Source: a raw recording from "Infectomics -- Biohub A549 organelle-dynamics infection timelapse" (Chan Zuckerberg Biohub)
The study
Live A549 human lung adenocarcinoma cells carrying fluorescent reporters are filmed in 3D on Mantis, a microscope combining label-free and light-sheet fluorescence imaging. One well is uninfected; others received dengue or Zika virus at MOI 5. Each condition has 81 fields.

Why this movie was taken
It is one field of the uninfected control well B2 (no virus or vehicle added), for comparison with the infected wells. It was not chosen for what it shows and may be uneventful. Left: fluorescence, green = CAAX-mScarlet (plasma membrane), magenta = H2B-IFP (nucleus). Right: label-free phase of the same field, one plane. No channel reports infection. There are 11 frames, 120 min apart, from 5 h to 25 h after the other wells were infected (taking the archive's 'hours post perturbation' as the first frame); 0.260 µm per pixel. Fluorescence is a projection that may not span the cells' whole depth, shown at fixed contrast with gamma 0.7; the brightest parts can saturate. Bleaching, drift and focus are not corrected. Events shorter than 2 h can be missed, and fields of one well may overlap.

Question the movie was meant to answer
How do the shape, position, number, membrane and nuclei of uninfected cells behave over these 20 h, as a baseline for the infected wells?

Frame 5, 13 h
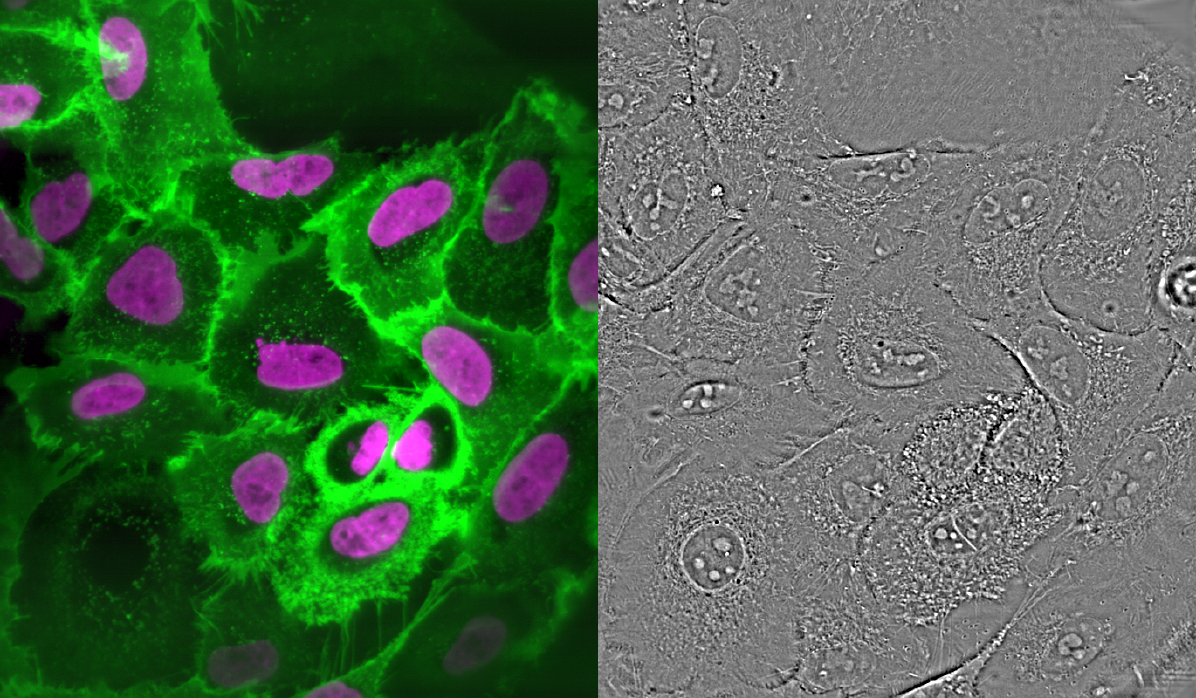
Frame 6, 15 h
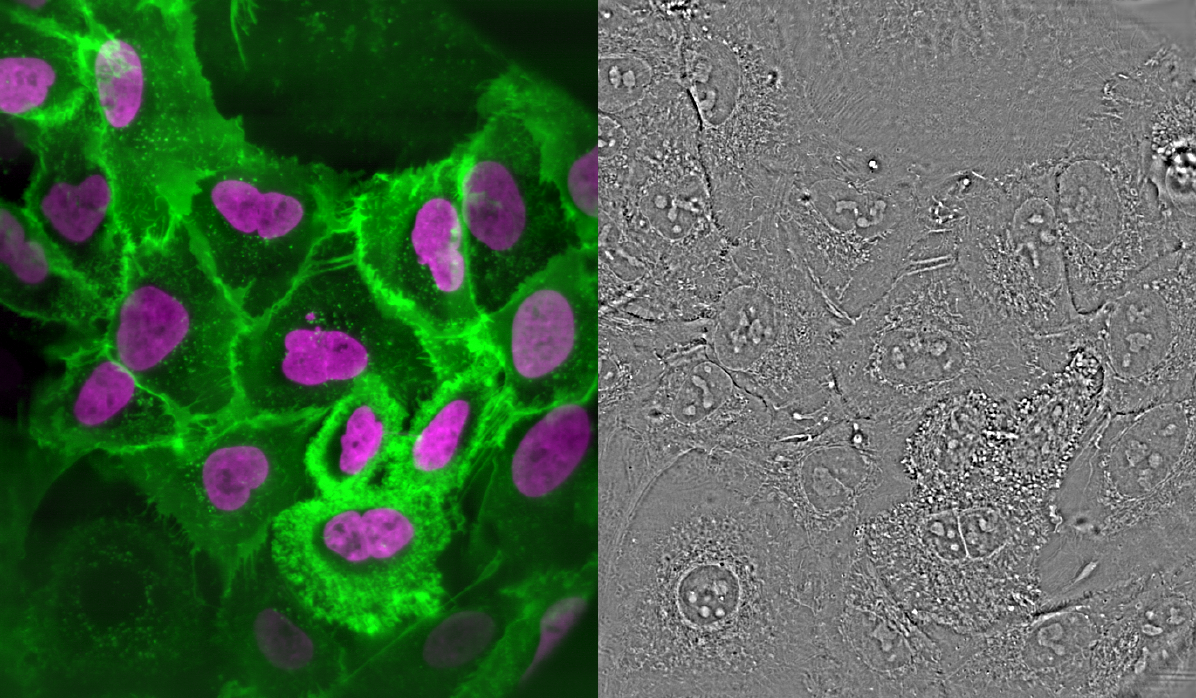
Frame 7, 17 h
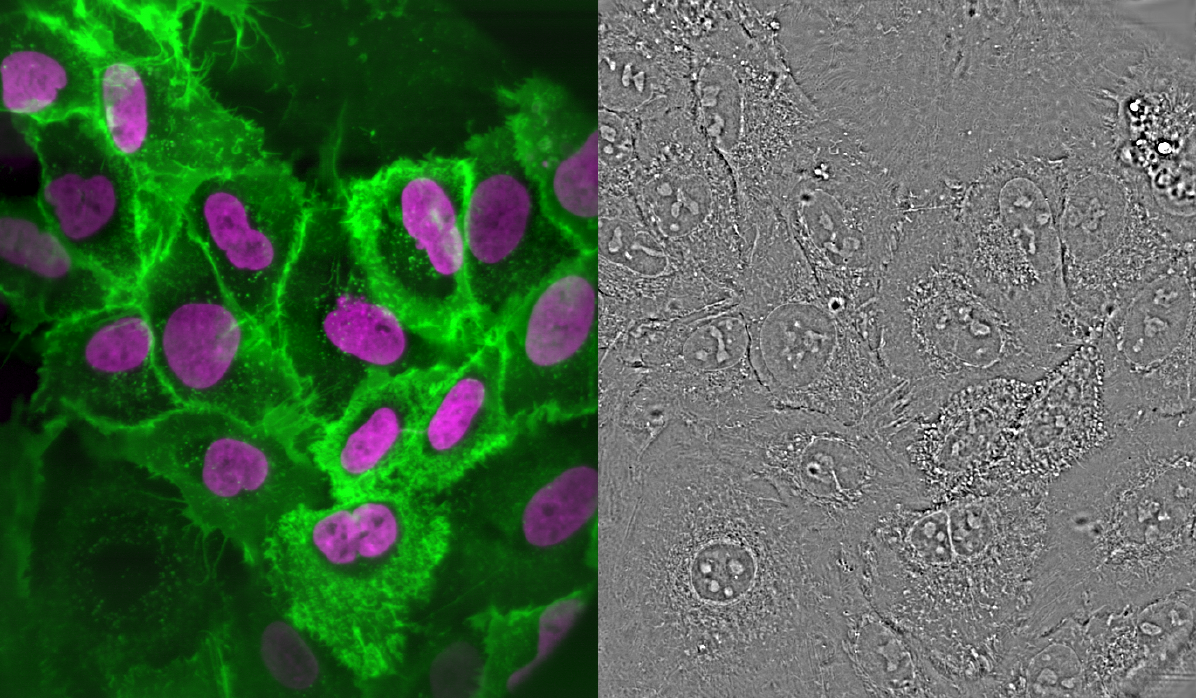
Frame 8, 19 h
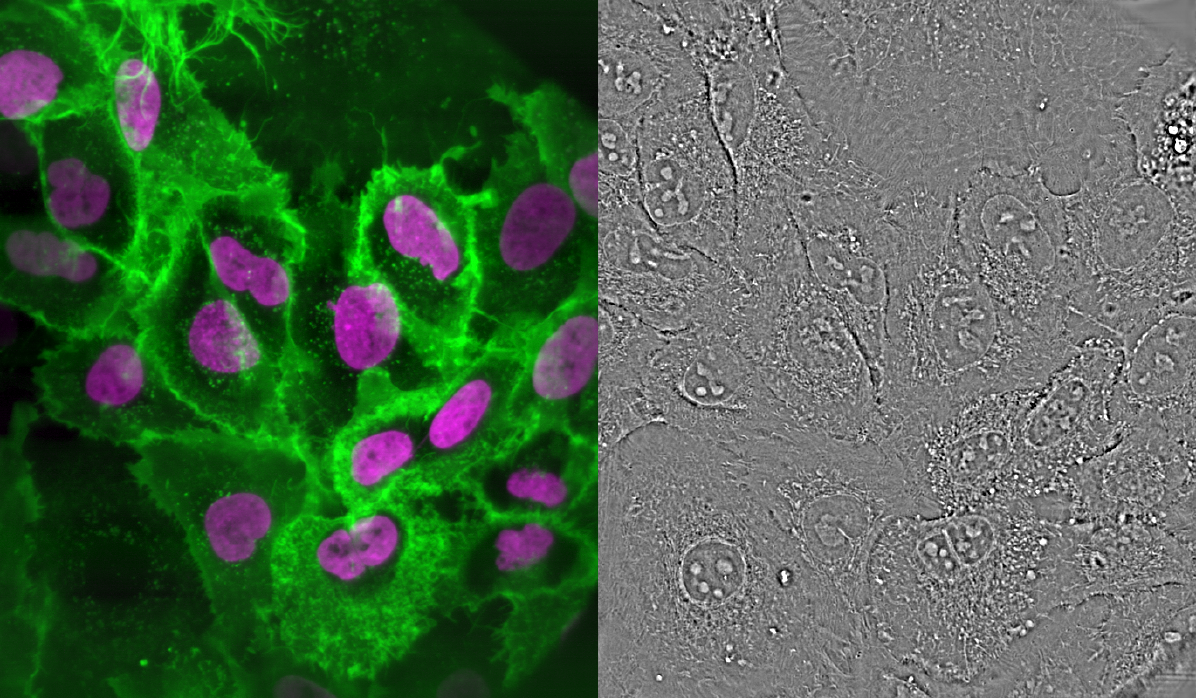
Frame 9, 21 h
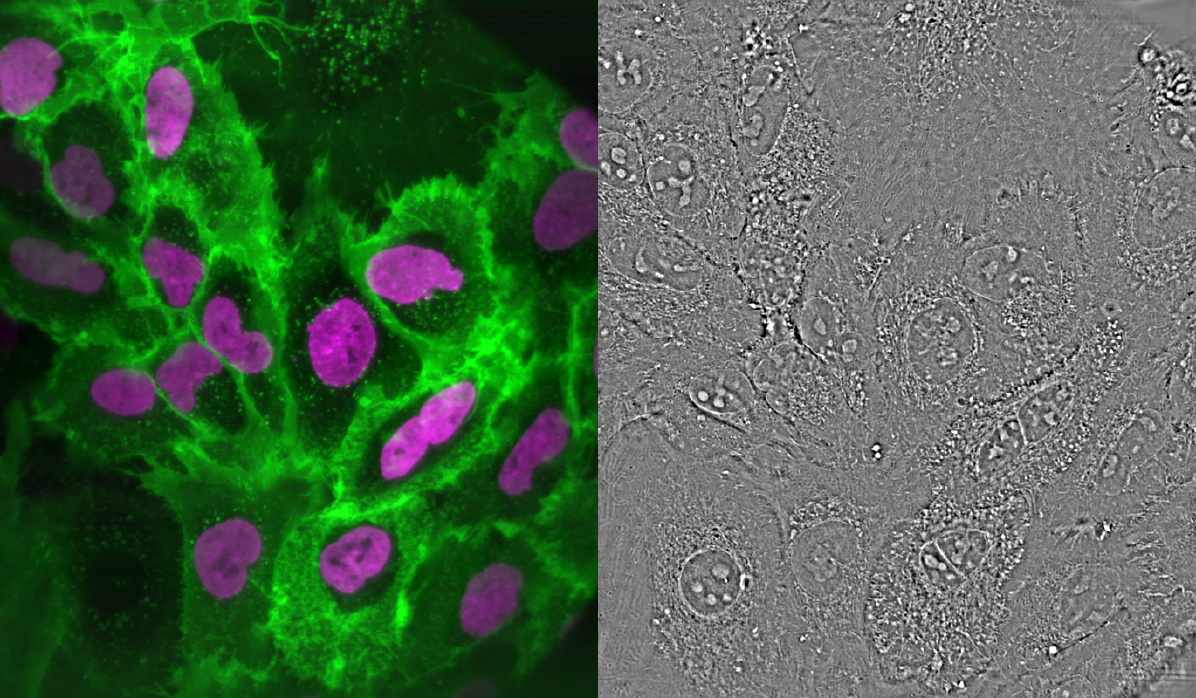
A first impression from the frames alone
A chromatin bridge precedes partition loss, then the two interphase nuclei draw together end to end and stay in contact. Frames: two daughter nuclei with a CAAX-rich partition at 13 h; an H2B thread between them at 15-19 h; partition gone by 19 h; nuclei touching end to end by 21 h and still touching at 25 h. Established knowledge: unresolved bridges can delay abscission and cause furrow regression in other human cells. Inference: the bridge caused the failure here. The less expected part is that the nuclei close a clear gap within about 2 h of losing the partition and then keep the same end-to-end contact. Residual bridge chromatin or envelope may tether them and shorten, or clustered centrosomes may pull them together. The whole sequence took about 8 h in an untreated control.

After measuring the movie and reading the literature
Daughter nuclei joined by DNA threads reunite
In one well of untreated lung cancer cells, four of four pairs of daughter nuclei whose joining chromatin thread was not seen to break later lay pressed together with no visible membrane between them, while the one pair whose thread snapped stayed far apart; what causes this is untested.

The tests that would show cause were not possible: no thread was cut, no regression without a bridge was available, no centrosome marker exists, and frames are 2 h apart in projection. What follows is sequence and association.

Cells normally finish division by cutting the last link between daughters. Chromatin trapped there can delay the cut, and the cell may break the thread, stay joined, or become one cell with two nuclei. The last outcome appears here in untreated A549 cells.

In the upper bright cell a wall separates two daughter nuclei at 13 h. An H2B thread joins them at 15-19 h. No wall is visible at 19 h, and the nuclei touch from 21 to 25 h, with a phase line between them. Wall loss is dated only to 13-19 h, because CAAX on and beside the thread falls together. The centres do not approach between 15 and 19 h; the final closing covers about 5 um.

Four of four pairs whose thread was not seen to break ended in contact: this cell, its lower neighbour, and one each in field_B_2_003000 and field_B_2_004008. The wall is absent before contact in two of four; in the others both changes fall in one interval. Only field_B_2_003000 shows long approach, from 35.3 um at 19 h to 4.6 um at 21 h. One of one pair with a broken thread, in field_B_2_001003, stayed about 52 um apart. All come from one well with possibly overlapping fields.

Several measurements oppose a pulling thread. Threads were slack before approach. In field_B_2_004008 the gap fell from 16.7 to 3.9 um and rose to 10.5 with the wall in place. In the broken pair the gap shrank from 70.4 to 51.6 um without a thread. That pair also kept its wall, so tether and shared cytoplasm cannot be separated. A shared cytoplasm alone may suffice.

Projection could hide a wall or make stacked nuclei look joined. The one-plane phase line and long contact make this unlikely in the two main cells, but field_B_2_004008 rests on one frame.

Late regression after an unbroken bridge is published: in PMC3343085, 3 of 14 filmed mammary cells became binucleate 4.6-12 h after anaphase. What may be left is the measured approach and lasting contact, and I could not view that paper's video. The record has no paper. This is a small new case of a known event; faster 3D filming with the thread cut would decide the mechanism.

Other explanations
1. The bridge shortens and hauls the nuclei together (about 0.15). For: thread present and short at 4-5 um gaps in two cells; the broken pair did not rejoin. Against: slack, wavy threads (main 17 h, field_B_2_003000 15 h). In field_B_2_004008 the gap fell from 16.7 um at 15 h to 3.9 at 17 h and rose to 10.5 at 19 h with a wall still visible, so nuclei come close and part again without wall loss or lasting capture. In field_B_2_001003 the gap fell from 70.4 um at 21 h to 51.6 at 25 h after the thread had broken, so approach needs no intact thread. The broken pair also kept separate cells, which confounds tether with wall.
2. Cell rounding or contraction after regression carries nuclei inward (about 0.2, overlaps the favoured view). Not tested: no cell outline measured.
3. The wall is hidden by the projection and these are two cells with overlapping nuclei (about 0.08 for main upper and lower; about 0.2 for field_B_2_004008, one frame). Against: single dark perinuclear zone and, in the main cells, a phase line from one plane with contact for 4 h and 14 h. The line itself could be two envelopes or envelopes plus membrane.
4. Thread is membrane or glow (about 0.03). Against: H2B signal above flank, ends on both nuclei, stubs after breakage. Weak for main lower, where it is short.
5. Nuclear fusion (about 0.05). Against: the phase line.
6. Light or reporter stress raises bridging: not testable.

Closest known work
Nearest: PMC3343085 (opened). H2B-GFP filming of human mammary cells with telomere-driven or bleomycin-induced bridges. Same: unbroken bridges led to furrow regression and binucleate cells 4.6-12 h after anaphase in 3 of 14; 5 of 14 broke and divided; 4 of 14 stayed joined by a string. Differs: inducing conditions, and the passages read do not measure nuclear approach or lasting contact. I could not see Figure 6 or Video S1, which may show it. Left as possibly new: only the measured approach and lasting end-to-end contact, in A549 with no bridge-inducing treatment.
PMC12217976 (opened): BLM and the abscission checkpoint; states that unresolved bridges end in regression or rupture, citing Steigemann 2009. No nuclear positioning in the passages read.
PMC8699595 (opened): review of bridge outcomes, including regression and tetraploidy. No nuclear approach in the passages read.
PMC8160109 (opened): review; actomyosin tension breaks bridges.
PMC5438690 (opened): binucleation in spheroids; no match for bridge or regression terms.
PMC2788420 (opened): centrosome proteins on nuclei in fused cells; no nuclear approach in the passages read.
PMC5192180 (abstract only): checkpoint failure gives a binucleate outcome.

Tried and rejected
- Bridge contrast at 7, 9 and 19 h in the main movie: paths of 1.6-2.9 um lie in nuclear glow and are not used as evidence; those frames rest on high-gain images.
- field_B_2_003000 at 13 h: segmentation picked the same nucleus twice ('merged'); discarded. Part of the thread is hidden there by a neighbour, so its continuity at 13 h is inferred.
- CAAX path means in field_B_2_003000 do not show a wall: ridge and flank are near equal at 9, 11 and 17-21 h. The wall there is an image judgement.
- field_B_2_004008 gaps after 17 h involve a nucleus touching the field edge; 23 h was not measured.
- Merged area does not always fall: main lower is 224 um2 merged against 213 before; main upper falls from 344 to 293.
- Control of regression without a bridge: none identified by eye and no systematic search. Sister pairs in field_B_2_002001 separated without a visible thread. The dim apposed pair there shows no thread, but a thread between touching nuclei could not be seen, so it only shows that contact is common.
- H2B totals as a test of chromatin return: not used, because of bleaching, saturation and projection.
- Drift: distances are within-frame, so drift cannot create them.
- Approach literature: checks gave no matching case.

